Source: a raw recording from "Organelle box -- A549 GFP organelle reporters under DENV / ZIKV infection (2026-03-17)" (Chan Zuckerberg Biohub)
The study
Live A549 human lung adenocarcinoma cells, each well carrying one GFP-tagged organelle marker, were imaged in 3D every 6 h on a spinning-disk confocal, uninfected or after dengue or Zika virus was added.

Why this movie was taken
It is one field of a systematic collection covering several organelle markers and conditions, not chosen for any event. This field is from the Zika well D2; with this marker there are 9 Zika fields, 9 dengue fields (C2) and 2 uninfected fields (A2). Left panel: GFP-tagged H2BC21, a chromatin marker, as a maximum projection that may not span the cells' whole depth, gamma 0.7, brightest parts may saturate. Right: label-free phase, one plane of a volume reconstructed from brightfield. Scale 0.353 µm per pixel. Five frames, at 0, 6, 12, 18 and 24 h after the first; filming began a few hours after virus addition, exact delay and dose not given. No channel shows which cells are infected. Cells can move, divide or detach unseen between frames. No bleaching, drift or focus correction was added; fields of one well may overlap and are not independent replicates.

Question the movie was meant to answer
Over 24 h in a Zika-exposed well, do the number, shape and chromatin appearance of nuclei, and the cells seen in phase, change or stay the same?

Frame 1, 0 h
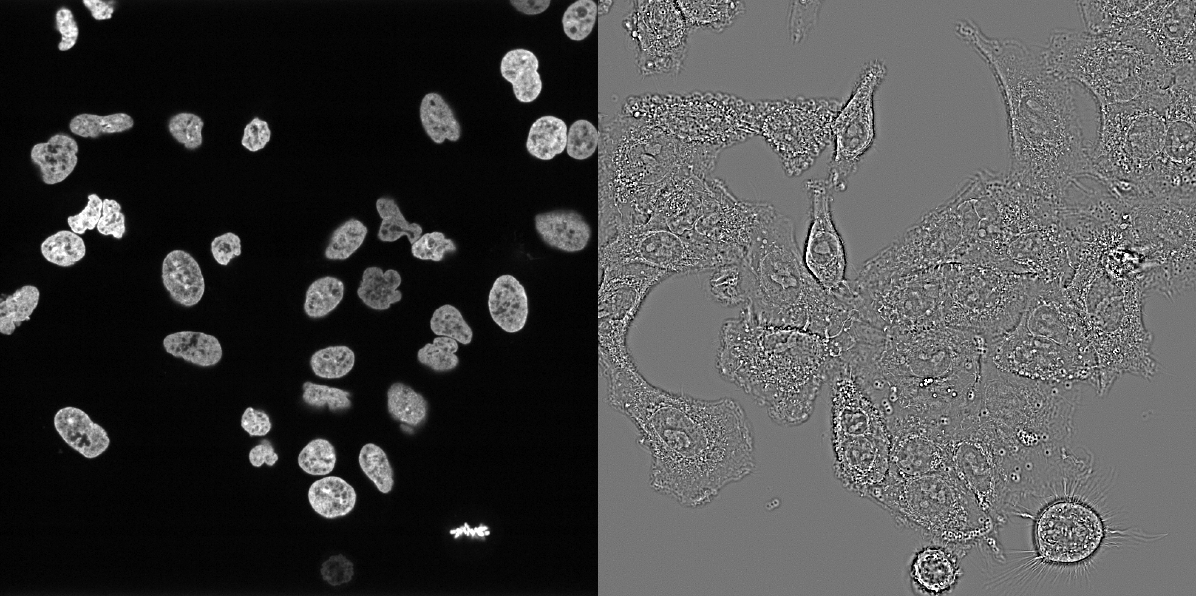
These A549 lung adenocarcinoma cells carry GFP on the core histone H2BC21, so the signal follows DNA packaging: diffuse in open chromatin, brighter where chromatin is compact, and excluded from dark holes that are mostly nucleoli. In other work, Zika virus enters by endocytosis and copies its RNA on remodelled ER membranes, often beside the nucleus. Chromatin would therefore mostly report indirect effects, such as nuclear deformation, altered division or the condensation of apoptosis. The experiment asks whether these appear over the next day.

For now, the population is largely attached and still cycling. Most cells are spread in flat, granular islands with open gaps between them, and about 40 nuclei mostly show textured interphase chromatin. One cell is in metaphase: its chromosomes form a compact, very bright plate seen edge-on, and its body has rounded up, held to the substrate by radiating retraction fibres. A second rounded cell has only a dim nucleus, perhaps because it lies partly outside the projected depth; whether it is dying or loosely attached is unclear. A shrunken, coarsely refractile body on the right holds no recognisable nucleus, only faint threads of histone signal, so at least one cell was probably dying or dead before filming began.

Several nuclei are already lobed or notched, and some are small and bright. Virus might contribute, but irregular nuclei are common in this cancer line, so this is a mixed baseline, not evidence of infection.

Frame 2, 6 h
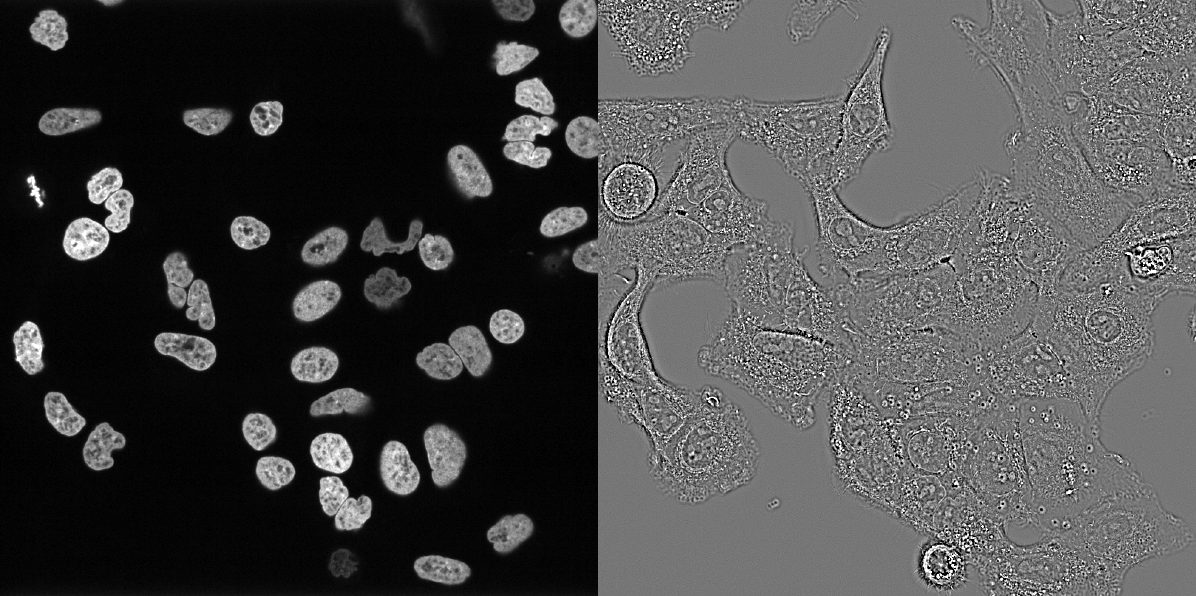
The population is still proliferating, with no sign of a halt in the cell cycle. The metaphase cell is gone, and two interphase nuclei in flat, spread cells near its former site are probably its daughters. A cell at the opposite edge has now rounded up with condensed chromosomes in a plate. A large round nucleus in the lower island has given way to two smaller, closely apposed ones, which also suggests division. In the left-central cells a large oval nucleus has given way to two narrow, deeply cleft ones lying side by side, probably daughters that were misshapen from the outset. Nuclei number about 40 at the start and 46 now, although migration across the field edge contributes.

The small paired nuclei in the same lower island have enlarged, from about 100 to 150 µm² each, and smoothed, as daughters do when chromatin decondenses in G1. So some small, irregular nuclei in the baseline were probably recently divided rather than sick.

One dim nucleus, already two lobes joined by a thin neck at the start, has stretched into a U, which could reflect cytoskeletal pulling, or viral remodelling that this marker cannot distinguish. The dim rounded cell persists without obvious fragmentation, and the refractile body on the right still holds only faint, broken histone signal. Widespread chromatin collapse or detachment is absent.

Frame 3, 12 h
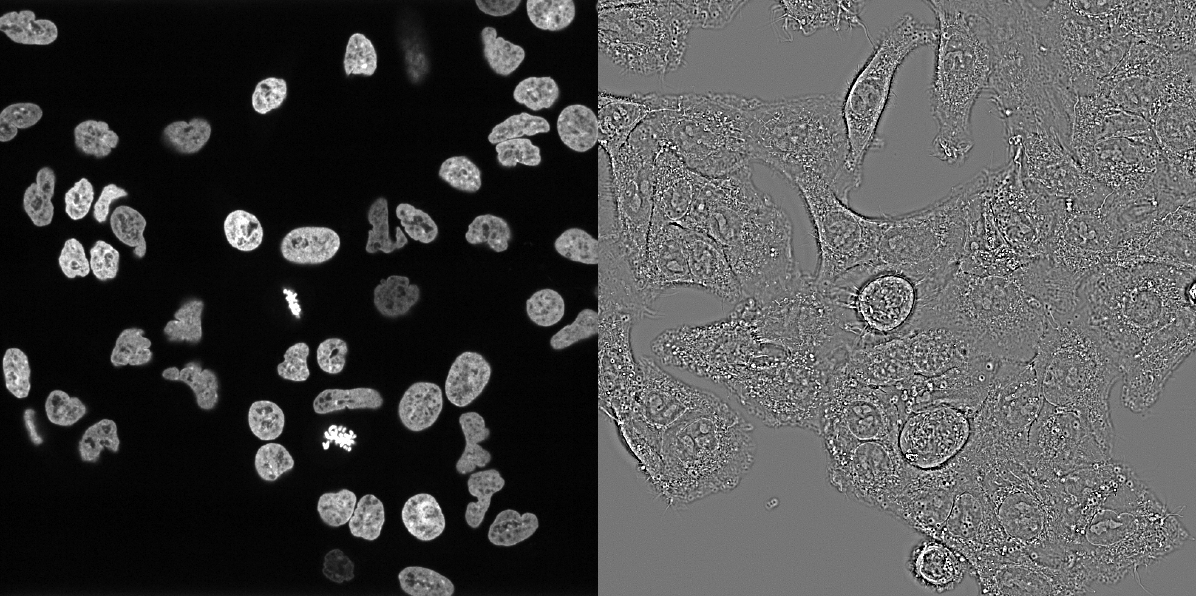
The cells keep entering and completing mitosis, so 12 h into imaging the virus-exposed population shows no general cell-cycle block. The earlier metaphase cell is gone. Two medium-bright nuclei close to its site, one notched and one trailing a small bud, are probably its daughters, because the brighter pair between them was already a pair at 0 and 6 h. The large bright neighbour has given way to a second small, bright pair whose summed histone signal is about that of the single nucleus, as expected after division. Two other cells are now dividing: one is rounded up with its chromosomes in an edge-on plate, and the other's chromosomes are still separately visible, probably late prometaphase, where a round interphase nucleus sat before. Nuclei now number just over 50, from division plus some migration.

The paired nuclei in the lower island have enlarged and smoothed further, as expected in G1. The U-shaped nucleus has folded into a hook without fragmenting, so it is being deformed rather than collapsing. Other dumbbell-shaped nuclei now lie below it, possibly squeezed by crowding; viral remodelling remains possible.

The label-poor refractile body has left its place on the right, and a similar body now lies cut by the right edge, so it has probably been shifted by moving neighbours. It was already without a proper nucleus at the start, so this is not a new loss.

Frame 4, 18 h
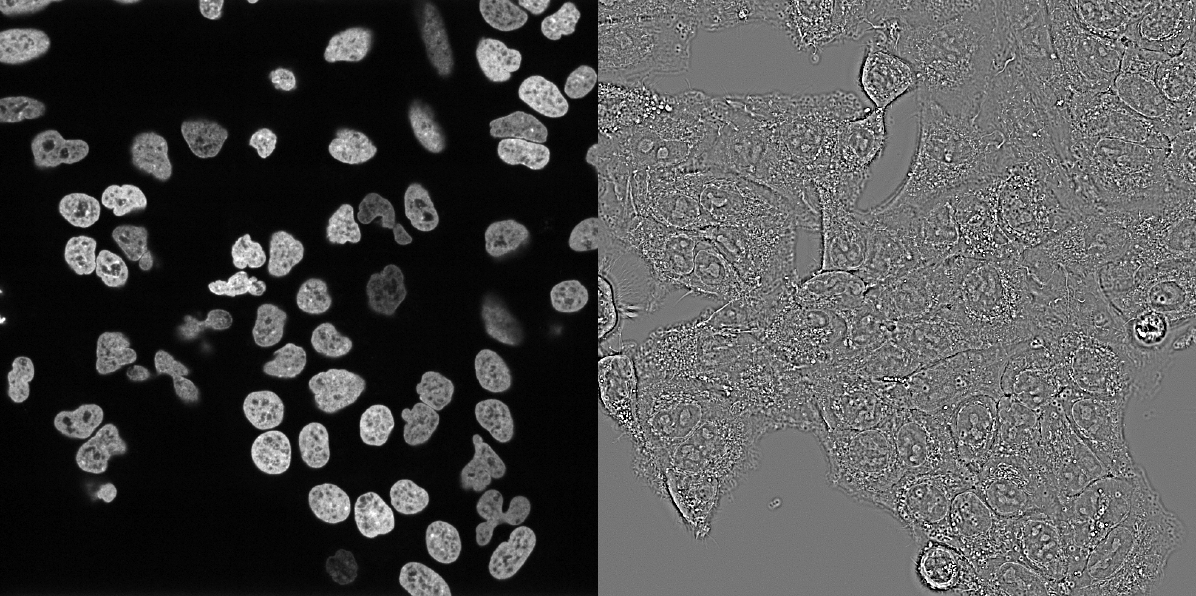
The culture is still expanding: both cells dividing at 12 h have left mitosis, and histone-labelled nuclei have risen from just over 50 to nearly 70, partly by movement across the field edges. Two smooth nuclei near the former prometaphase cell are probably its daughters. To its right, two large oval nuclei have given way to two pairs of smaller ones, and the spindle cell beside the gap now looks like two cells, each with a small, bright nucleus. Spreading cells have narrowed the gaps. Mitosis continues as well: a rounded cell cut by the left edge, anchored by retraction fibres, just shows two very bright, condensed pieces of chromatin about 10 µm apart, the ends of a plate or separating chromosomes.

Nuclear deformation has advanced in a minority. The hooked nucleus has drawn one lobe out on a very narrow neck, two of the left-central nuclei have become dumbbells, a lower dumbbell is now three-lobed, and small nuclear bodies lie among the left-hand cells. Crowding, faulty segregation or viral remodelling could contribute.

The refractile body is probably the shrunken one now back inside the right edge, still with only a trace of histone signal, so it had shifted; it is probably a dead cell. Collapse is not widespread.

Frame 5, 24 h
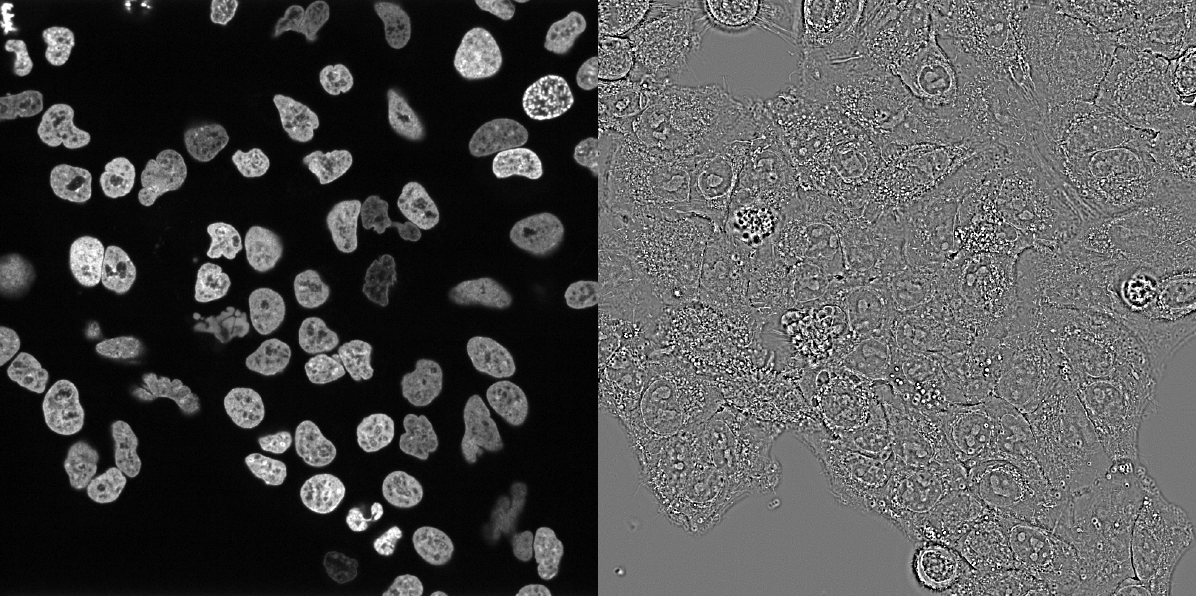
The population keeps growing while a minority of cells deteriorates, so the well shows divergence, not uniform collapse. Nuclei rise from nearly 70 to almost 80, partly through edge crossings. In the lower island two large nuclei have each given way to a small pair. A nucleus toward the upper right has coarse, speckled chromatin, probably prophase, and two rounded cells at the top edge hold compact, very bright chromosomes, one as a plate and the other only just inside the field. Another bright pair, one member constricted into beads joined by a thin strand, could be faulty segregation or early apoptosis.

The damage is clearest in the left-central dumbbell cell: its probable successor nucleus is dim, smooth and cracked into lobes without nucleolar holes, inside a cytoplasm now packed with coarse granules or vacuoles. A nearby dumbbell has become a segmented chain. The dim lobed nucleus below the hook has shrunk from about 200 to 160 µm² and crinkled. The hook's lobe is still tied to its body by a strand. A new shrunken body with only specks of histone signal sits on the left, probably a dead cell; the one on the right has been label-poor since the start. Zika infection can fill cells with ER-derived vacuoles (PMC6971992), but without an infection marker crowding or spontaneous death remain possible.

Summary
H2BC21-GFP packages DNA in these A549 cells, so it shows chromatin through the cell cycle and in deteriorating nuclei. At 0 h, spread cells with textured interphase nuclei surrounded open gaps, and one rounded cell was in metaphase. Some nuclei were already lobed, and one shrunken body was already almost without histone signal. Division continued: another plate appeared at 6 h and two mitotic cells at 12 h. Both had left mitosis by 18 h, with smaller, probably daughter, nuclei nearby, while another rounded cell at the left edge showed condensed chromatin. At 24 h a probable prophase and two cells with very compact chromosomes at the top edge showed that cells still entered mitosis. Nuclei rose from about 40 to almost 80, helped by migration across the field edges, and spreading cells narrowed the gaps.

A minority diverged. One nucleus, necked from the start, stretched into a U by 6 h, folded into a hook by 12 h and held one lobe on a thin strand at 18 and 24 h. Small nuclear bodies and lobed chains followed. By 24 h one granular or vacuolated cell held a dim, fragmented-looking nucleus, and a second shrunken, label-poor body had appeared.

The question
This field answers the descriptive question partly. Nuclei increase at every step, and mitotic figures in all five frames argue against a general cell-cycle block. Most nuclei keep textured chromatin with nucleolar holes. Shape changes most in a minority, seen in the hooked nucleus from 6 h and the lobed nuclei at 18 and 24 h. Phase shows a denser sheet, with vacuolation and probable death clearest at 24 h. Two uninfected fields of the same collection also roughly doubled their nuclei and contained lobed or budded nuclei and a granular cell with broken histone signal, so none of these alone marks infection. A cell packed with coarse vacuoles around a cracked nucleus was not seen in those two at 24 h, but two fields of one well cannot show that it is specific. Continued growth does not exclude infection either: in other work, wild-type A549 cells kept their confluency for six days after low-dose Zika (PMC7349056). Whether Zika causes the changes is not answered: infected cells are unmarked, and six-hour gaps hide lineages and deaths.

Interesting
1. Dim nuclei deform without obvious division. The hooked nucleus and a dim, lobed neighbour probably persist throughout. The neighbour's summed histone signal falls at every step, by about 60% in all, while the typical nucleus stays equally bright, and it is shrivelled by 24 h. They could be arrested, infected, low-expressing or moving out of the projected depth. Persistence is moderately sure, cause unknown. Image every 10 minutes, then stain for viral envelope protein, DNA and lamin, beside uninfected wells.

2. One cell's nucleus becomes cracked-looking as coarse granules or vacuoles fill its cytoplasm at 24 h. In other work, Zika causes ER-derived vacuolation and paraptosis-like death (PMC6971992). The association is fairly sure in one cell, but its earlier identity is less so. Test with an ER marker, viral staining and caspase reporters.

3. A rounded cell at the lower edge stays attached with a dim nucleus for all 24 h. Its uncondensed chromatin argues against mitotic arrest; it may be poorly adherent, dying slowly or sitting above the sheet. Persistence is fairly sure, interpretation weak. Use full-depth imaging and a viability dye.

